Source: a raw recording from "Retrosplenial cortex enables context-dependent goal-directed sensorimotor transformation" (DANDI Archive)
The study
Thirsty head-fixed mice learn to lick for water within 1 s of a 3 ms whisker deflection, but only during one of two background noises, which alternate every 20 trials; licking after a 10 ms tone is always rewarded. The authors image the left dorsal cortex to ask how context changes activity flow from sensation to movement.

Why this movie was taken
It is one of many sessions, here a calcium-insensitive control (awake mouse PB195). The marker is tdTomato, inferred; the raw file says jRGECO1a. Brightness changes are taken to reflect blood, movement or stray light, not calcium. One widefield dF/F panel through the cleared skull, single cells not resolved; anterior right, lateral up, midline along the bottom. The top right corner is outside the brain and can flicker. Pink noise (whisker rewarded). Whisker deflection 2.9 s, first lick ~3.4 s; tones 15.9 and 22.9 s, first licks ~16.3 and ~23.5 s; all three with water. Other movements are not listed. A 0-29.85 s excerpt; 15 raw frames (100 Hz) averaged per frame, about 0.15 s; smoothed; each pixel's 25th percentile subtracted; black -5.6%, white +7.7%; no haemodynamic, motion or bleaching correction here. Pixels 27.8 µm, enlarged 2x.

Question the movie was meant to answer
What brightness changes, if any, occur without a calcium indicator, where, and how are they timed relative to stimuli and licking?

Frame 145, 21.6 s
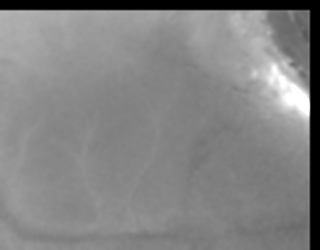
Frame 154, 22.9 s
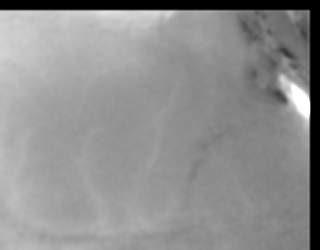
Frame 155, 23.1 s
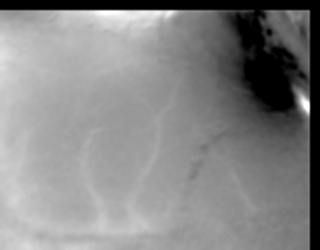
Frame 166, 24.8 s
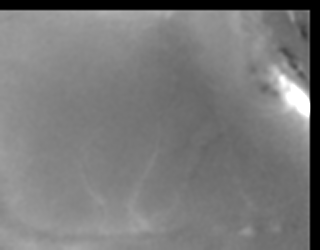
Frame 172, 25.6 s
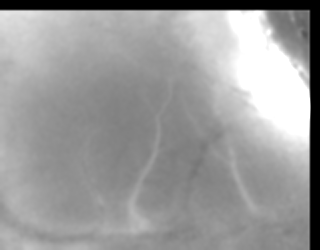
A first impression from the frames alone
Lateral vessel tree may run out of phase with the anteromedial presumed artery. Frames: at 0.8-2.5 s a lateral tree, including an arc and an oblique branch, is dark while the main veins are bright. At 18.8-19.5 s and 28.1 s faint bright lines appear on much the same lateral courses, while the anteromedial presumed artery is dark. The notes treat both as pial arteries but do not follow the lateral tree later. Knowledge: lateral dorsal cortex is supplied mainly by the middle cerebral artery and medial cortex mainly by the anterior cerebral artery. Inference: the two supplies may dilate and constrict at different times, which would help explain why drainage territories fall out of step. The alternative is that the oblique bright line is the upstream end of the middle vein carrying fresh blood; the arc is harder to explain that way.

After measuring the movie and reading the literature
Lateral arteries flip; no steady two-supply offset
In one mouse, faint arteries on the side of the cortex really change from dark to slightly bright, and one is partly blurred with a vein beside it, but a steady timing difference from the front artery did not hold in a second recording, although a brief delay after the strongest events remains possible.

Three tests the claim needs could not be run: labelling arteries and veins from reflectance, registering raw frames, and averaging many licks. Vessel identities and mechanism below are therefore inferred, and all timing concerns one mouse.

The first reader saw a lateral vessel tree turn from dark to faintly bright while a curved anteromedial (AM) vessel was dark, and suggested that two arterial supplies dilate at different times.

The lines are real. In the first three seconds an arc, an oblique branch and its medial continuation are about 0.5% darker than their flanks while large veins become bright. The later bright arc is only 0.1-0.2% but stands 3-6 SD above displaced copies of its path, on the same course as the dark one (17 bright and 7 dark bins).

The oblique line is mixed. At frames 124-133 and 175-182 the bright line sits beside the dark one, towards the middle vein, at 6 of 6 positions each; at 186-189 and 136-140 at 0 of 8 and 0 of 7. Over the whole clip only 6 of 22 bright bins are clearly offset, with 7 of 20 and 1 of 17 in two sister movies. A neighbouring vein thus explains part of the reversal, not all.

Is the lateral tree out of step with the AM vessel? In the first three seconds, yes. After about 5 s, zero-lag correlations are -0.02, -0.21 and +0.32 for three lateral segments. A 1.5 s lateral lead appears mainly from 24-28 s, where the AM profile is also partly displaced. In rec_16214271 the vein-free branch moves with the AM vessel (r 0.72), while oblique and arc are uncorrelated with it. So a steady offset holds in neither testable sister movie.

One result favours the first reader. Of the four strongest lateral episodes in three movies, three are followed by an AM minimum 1.0-2.1 s later. The search was forward only, and weaker episodes in rec_16214271 mostly give 0-0.6 s, so I put a brief, event-linked delay at 15%.

The best account is ordinary: arteries darken by dilation, veins brighten by oxygenation, and close pairs blur. Reflectance imaging describes these opposite signals (PMC5003860), blood-driven brightness changes are documented for GFP (PMC12119086), and neighbouring arterioles may oscillate independently (PMC12361817). The source passages read report no vessel timing. The excerpt's percentile baseline sets what counts as bright, so opposite signs alone cannot prove opposite diameters.

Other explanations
(a) Displacement or focus change at AM contributes to its brief bright phases, about 50% as a contributor. For: bright/dark dipole in rec_16214282 frames 21-25 (+0.33/-0.12%) and sideways shift at 31-35; antisymmetric share 0.47 in main at 164-169, inside the very episode that carries the lag. Against: share 0.01-0.05 in the other main epochs tested, including 1-20 and the 175-182 minimum.
(b) AM is a dural or other vessel that constricts during movement, about 12%. For: bright while lateral vessels darken at 0-3 s; published dural constriction (PMC4181491, opening only). Against: AM darkens when veins brighten (r -0.86). Its layer is unknown.
(c) Two arterial supplies with a brief, event-linked delay, about 15%. For: 3 of the 4 strongest lateral episodes are followed by an AM minimum at 1.0-2.1 s. Against: forward-only search; weaker episodes in rec_16214271 mostly 0-0.6 s; distal branch fails the lag test (p 0.19); AM's parent artery unknown.
(d) Noise or display only, under 5%: the arc exceeds displaced copies of itself.
(e) Whole-field shift moves the oblique line: unlikely; the nearby vein centre moves under 1.3 px and to the other side.

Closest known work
Nearest opened: PMC5003860 (passages). Same: arterioles gain total haemoglobin with little deoxyhaemoglobin change, veins lose deoxyhaemoglobin with little dilation, and the compartments can be unmixed. Differs: reflectance at 530/630 nm. What is left as new: only the same opposite artery/vein signals seen in a red control protein through the skull, and an unproven brief delay between two vessels of one mouse.
PMC12119086 (opened, passages): GFP brightness changes from blood occlusion, spatially uneven. Differs: green label, no paired artery-vein tracing in passages read.
PMC11931294 (opened, passages): artery, vein, draining and meningeal vein differ in sign and timing at locomotion onset. Differs: reflectance, one cortical region.
PMC12361817 (opened, passages): vasomotion by laser speckle, artery-to-vein delay 0.33 s; says neighbouring arterioles may oscillate independently. Differs: no cerebral-artery territory comparison found by keyword.
PMC4181491 (not opened, search opening only): most dural vessels constrict in locomotion.
PMC10581232 (tried, not in the open collection).

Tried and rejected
Single-Gaussian tracing of the oblique, rejected because its centre moved with epoch. 'Overlap explains the reversal', my first reading, narrowed after a check: it holds in 6 of 22 bright bins. Whole-clip correlation, rejected: first 5 s dominate. Lag test as a general result, rejected: weakens without the last 50 frames, fails for the distal branch, absent in rec_16214271. Lick alignment (3 licks): lateral dip 1-2.5 s after the 23.5 s lick (-0.49% oblique, -0.25% arc), about -0.1% oblique after 16.3 s, masked at 3.4 s; too few.
Could processing produce it? The 25th-percentile baseline sets which level counts as bright or dark, so static opposite signs depend on it; lags do not. 15-frame averaging (0.15 s) cannot make a 1.5 s lag. The 30 s excerpt starts mid-event and holds one strong later episode. Smoothing and 2x enlargement blend vessels 1.5-2 raw px apart. Upper lateral pixels clip to black in the first second or so, weakening arc contrast there. Frame registration was not possible; motion was judged by profile antisymmetry.

